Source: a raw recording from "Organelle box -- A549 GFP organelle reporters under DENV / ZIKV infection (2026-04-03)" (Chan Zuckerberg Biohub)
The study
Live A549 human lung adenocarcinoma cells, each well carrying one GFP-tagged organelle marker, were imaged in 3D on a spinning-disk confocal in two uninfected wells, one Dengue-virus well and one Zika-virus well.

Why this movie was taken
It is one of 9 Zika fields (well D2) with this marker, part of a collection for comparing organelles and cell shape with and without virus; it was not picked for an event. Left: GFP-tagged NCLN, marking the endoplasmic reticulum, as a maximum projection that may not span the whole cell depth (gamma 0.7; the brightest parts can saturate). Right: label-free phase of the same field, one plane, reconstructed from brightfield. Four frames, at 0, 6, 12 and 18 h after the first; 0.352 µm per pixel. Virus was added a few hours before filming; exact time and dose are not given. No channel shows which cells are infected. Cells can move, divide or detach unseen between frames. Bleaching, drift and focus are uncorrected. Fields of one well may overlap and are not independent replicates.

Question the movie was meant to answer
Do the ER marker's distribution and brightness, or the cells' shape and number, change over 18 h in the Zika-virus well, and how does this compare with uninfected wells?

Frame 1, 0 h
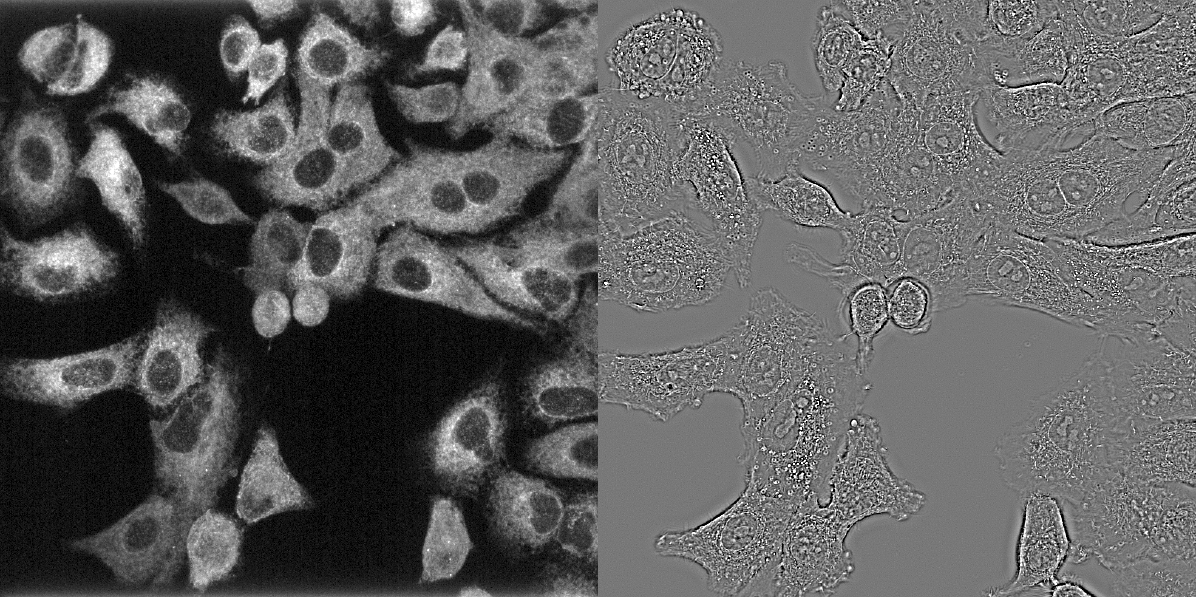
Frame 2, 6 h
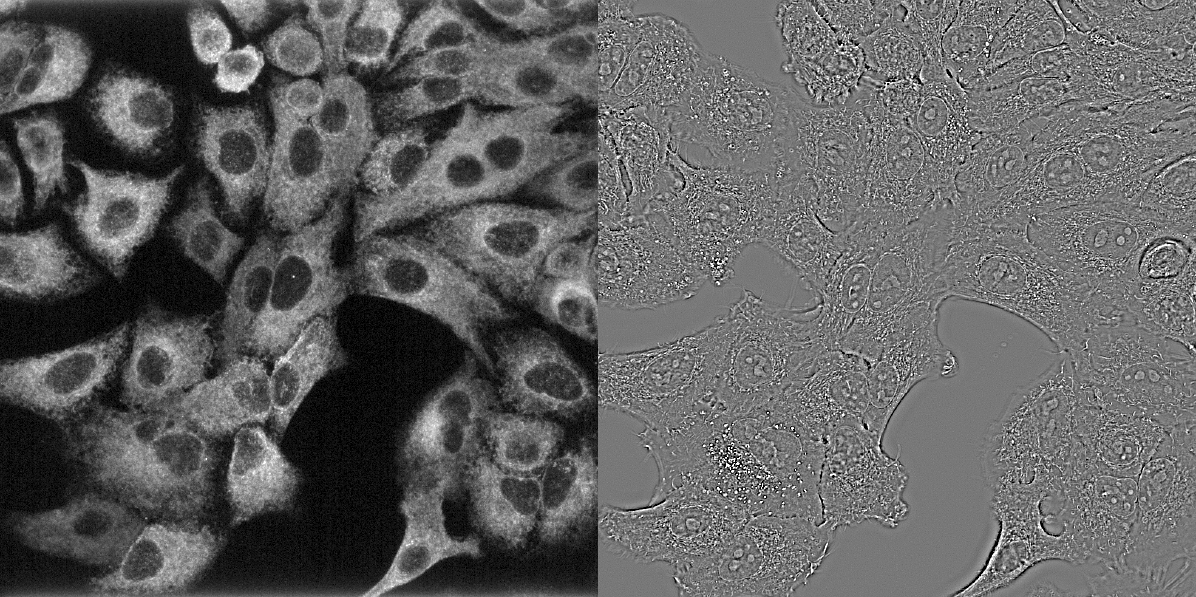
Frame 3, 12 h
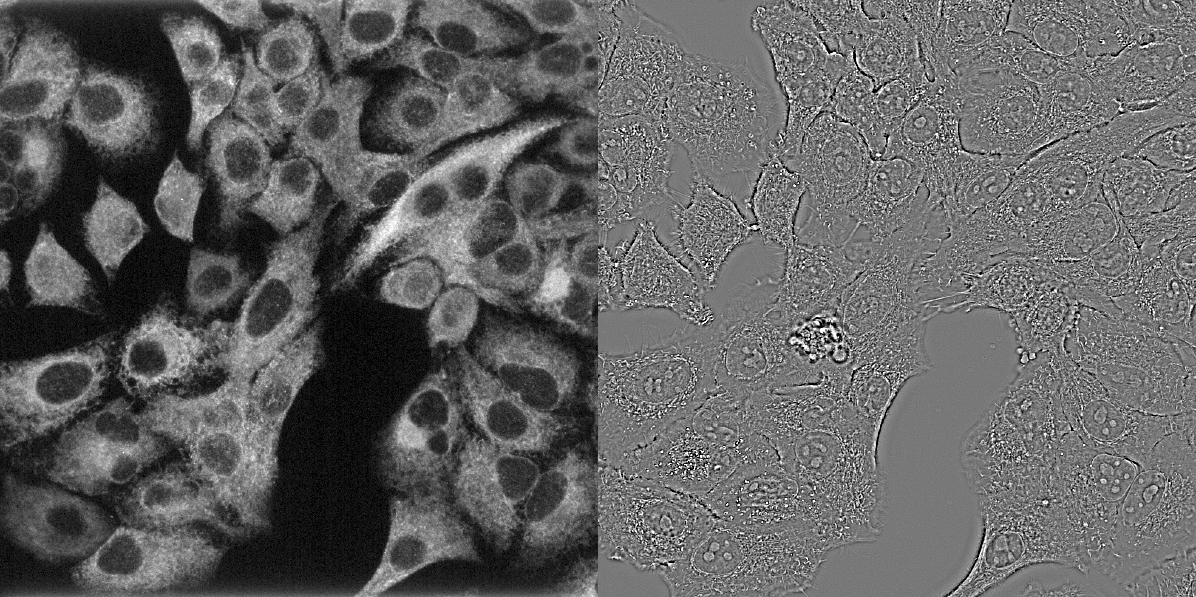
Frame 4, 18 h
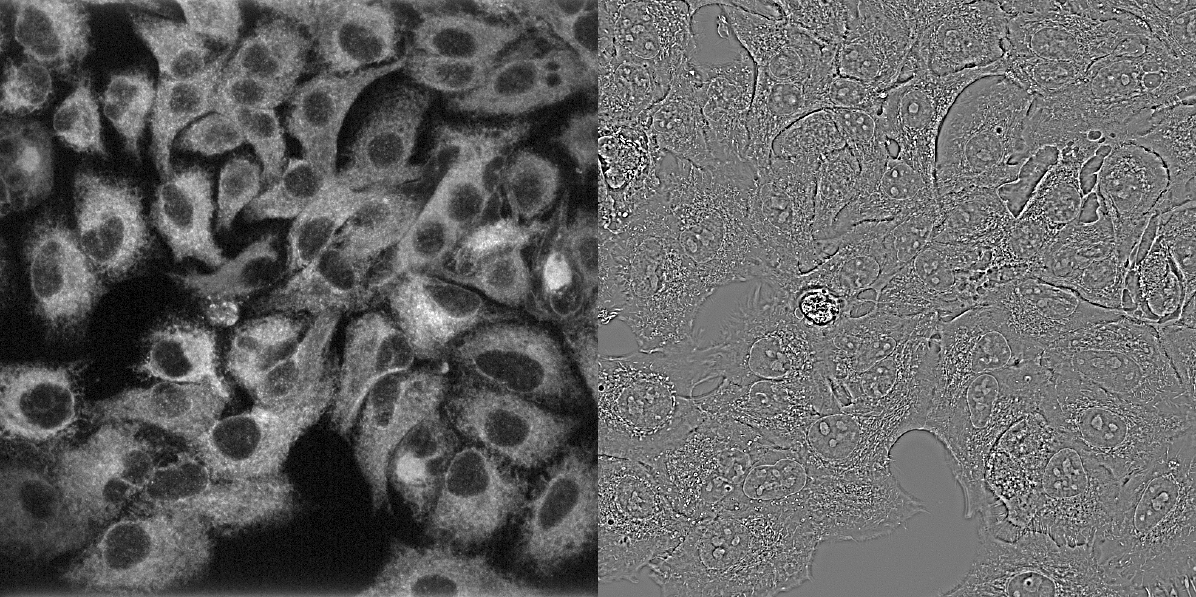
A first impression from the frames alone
A soft ER patch condenses into a compact NCLN mass in the indentation of a lobed nucleus. This is the best-staged ER change in the movie. NCLN forms a soft juxtanuclear patch at 6 h and a sharply bounded mass at 12 and 18 h. By 18 h the same cell is coarsely granular and strongly outlined in phase. In other work Zika gathers ER into perinuclear replication compartments, so a forming compartment is a reasonable inference. The nucleus is already two-lobed when the patch is soft, so existing nuclear shape may choose where the ER gathers, rather than the mass creating the indentation. Infection is unmarked, and identity across 6 h gaps is probable rather than certain.

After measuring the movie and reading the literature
Cell's ER gathers into a mass beside nucleus
In a Zika-well lung cell of unknown infection status, the endoplasmic reticulum draws together over 18 hours into a compact clump beside a lobed nucleus; about 10 cells in three Zika fields showed such clumps and none did in three uninfected fields by eye, which fits a Zika replication compartment already described in print.

No channel shows infection, dsRNA or viral protein, there is one Zika well, and no z-stack is available. The cause is therefore inferred throughout.

What is seen: in one cell, the ER marked by NCLN is a broad crescent at 0 h, a soft patch at 6 h, and a compact mass of about 80 um2 in the notch of a two-lobed nucleus at 12 and 18 h. It neither brightens nor shrinks between 6 and 18 h; its outline sharpens (relative edge gradient 0.059, 0.097, 0.098). Focus may exaggerate the 6-to-12 h step, because the nuclear edge is also sharpest at 12 h, but at 18 h the nuclear edge is soft again while the mass is sharp. Saturation is excluded. Phase granularity at 18 h is real (95th percentile). Identity across frames is probable. A thick stack of cytoplasm in the projection could still produce such a mass.

Does it repeat? In 209 shuffled patches, 19 of 126 from Zika fields and 0 of 83 from uninfected fields were scored as discrete masses. These are about 10 cells: 3 here, 6 in ZIKV_6, 1 in ZIKV_0. Scoring was partly unblinded by earlier viewing. An automatic test on the same patches agrees in direction but not in absence: late Zika 33/69, late uninfected 9/37, with looser settings separating little. An earlier automatic count failed to separate them. Soft patches like the target's at 6 h also occur in uninfected cells. The claim is thus an excess in three fields of one Zika well, not specificity to Zika or to infected cells.

The best explanation is a forming Zika replication compartment (about 75% for this cell). The finding's further idea, that nuclear shape chooses the site, is unresolved: of three cells judgeable beforehand, two were lobed or binucleate first (the target and the ZIKV_0 cell) and one in ZIKV_6 went from oval to crescent around its mass. Automatic nuclear-shape measurement found no difference but was too poor to count.

The record has no paper. The biology is in print: Zika condenses the ER into one compartment beside a typically bean-shaped nucleus (PMC8699624); ER clusters converge live into perinuclear compartments of 50-300 um2 from about 16 h (PMC10754076); in A549, replication vesicles and modified ER cluster on one side of the nucleus (PMC13288479). What is left is a live NCLN view in A549 cells: a useful label-free-of-virus hint, not a new phenomenon.

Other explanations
1. Thick perinuclear cytoplasm stacked in the maximum projection. For: rounded cells and soft patches occur in controls, 9/37 late uninfected patches pass the automatic test, and the 18 h target is contracted; no z-stack is available to exclude it. Against: plateau with a step inside a dimmer cell, compact at 12 h before the phase change. About 12% for this cell.
2. Ordinary centrosomal ER crowding in a cell with a lobed nucleus. For: an uninfected multinucleate or multilobed cell (uninfected1_5, about (567,475), 12-18 h) has a juxtanuclear patch. Against: that patch is diffuse. About 8%.
3. Stress or early-death ER collapse without replication. For: granular phase at 18 h. Against: mass compact at 12 h, when phase is at the 74th percentile. About 5%; infection could also cause it.
4. Focus, bleaching, saturation or display. Focus may exaggerate the 6-to-12 h sharpening; saturation is excluded and bleaching would not create a bounded mass. Under 3% as whole cause.
5. Mistaken identity between frames: weakens the staging, not the presence of the mass.

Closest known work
Nearest: PMC8699624 (opened, passages). In SNB19 cells Zika condenses the dispersed ER into one compact viroplasm beside the nucleus (mature in 23% of infected cells at 12 h, 79% at 24 h), the nucleus 'typically distorted into a concave bean-like shape'; text cites Figure 1a-e,h and Movie S1 (not seen). Same: staging, position, nuclear concavity. Differs: astrocytoma, viral labels, other ER markers.
PMC10754076 (opened, passages): live super-resolution of ER clusters merging into perinuclear compartments of 50-300 um2 from about 16 h, in HeLa, with dsRNA/NS proteins. Differs: reporter, cells, time resolution.
PMC13288479 (opened, passages): Zika/West Nile replication vesicles and modified ER cluster on one side of the nucleus at the MTOC in A549. Same cell line; fixed immunofluorescence in the passages read, no NCLN.
PMC7708840 (opened, passages): dense crescent-shaped central ER overlapping dsRNA in Zika-infected U87.
PMC13517270 (opened, passages): NS3 alone drives a similar compartment.
PMC10766649 (opened, passages): SUN2 and flavivirus replication organelles; no nuclear indentation in passages returned.
Left as new: only a live NCLN view in A549, and the unsettled order of nuclear lobing and ER condensation.

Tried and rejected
- Automatic count of compact bright objects: did not separate conditions; rounded whole cells pass.
- Automatic step-to-in-cell test: recovers 19/19 strict masses, separates late Zika from uninfected only at the strictest cut-off (33/69 vs 9/37), confounded by crowding.
- Loose visual scoring: 15 further calls, 3 of them uninfected (uninfected1_5 at 12 and 18 h, uninfected1_6 at 0 h); the target's own 6 h patch is in this loose class, so the soft stage is not specific.
- Automatic nuclear solidity: no Zika/uninfected difference, but it missed many nuclei, including indented ones, and outlined gaps; not valid as a negative.
- Threshold tracing of the target nucleus failed.
- Cell totals per field were not counted, so no per-cell frequency is claimed.
- Not run: Dengue fields, z-stack, viral stain.

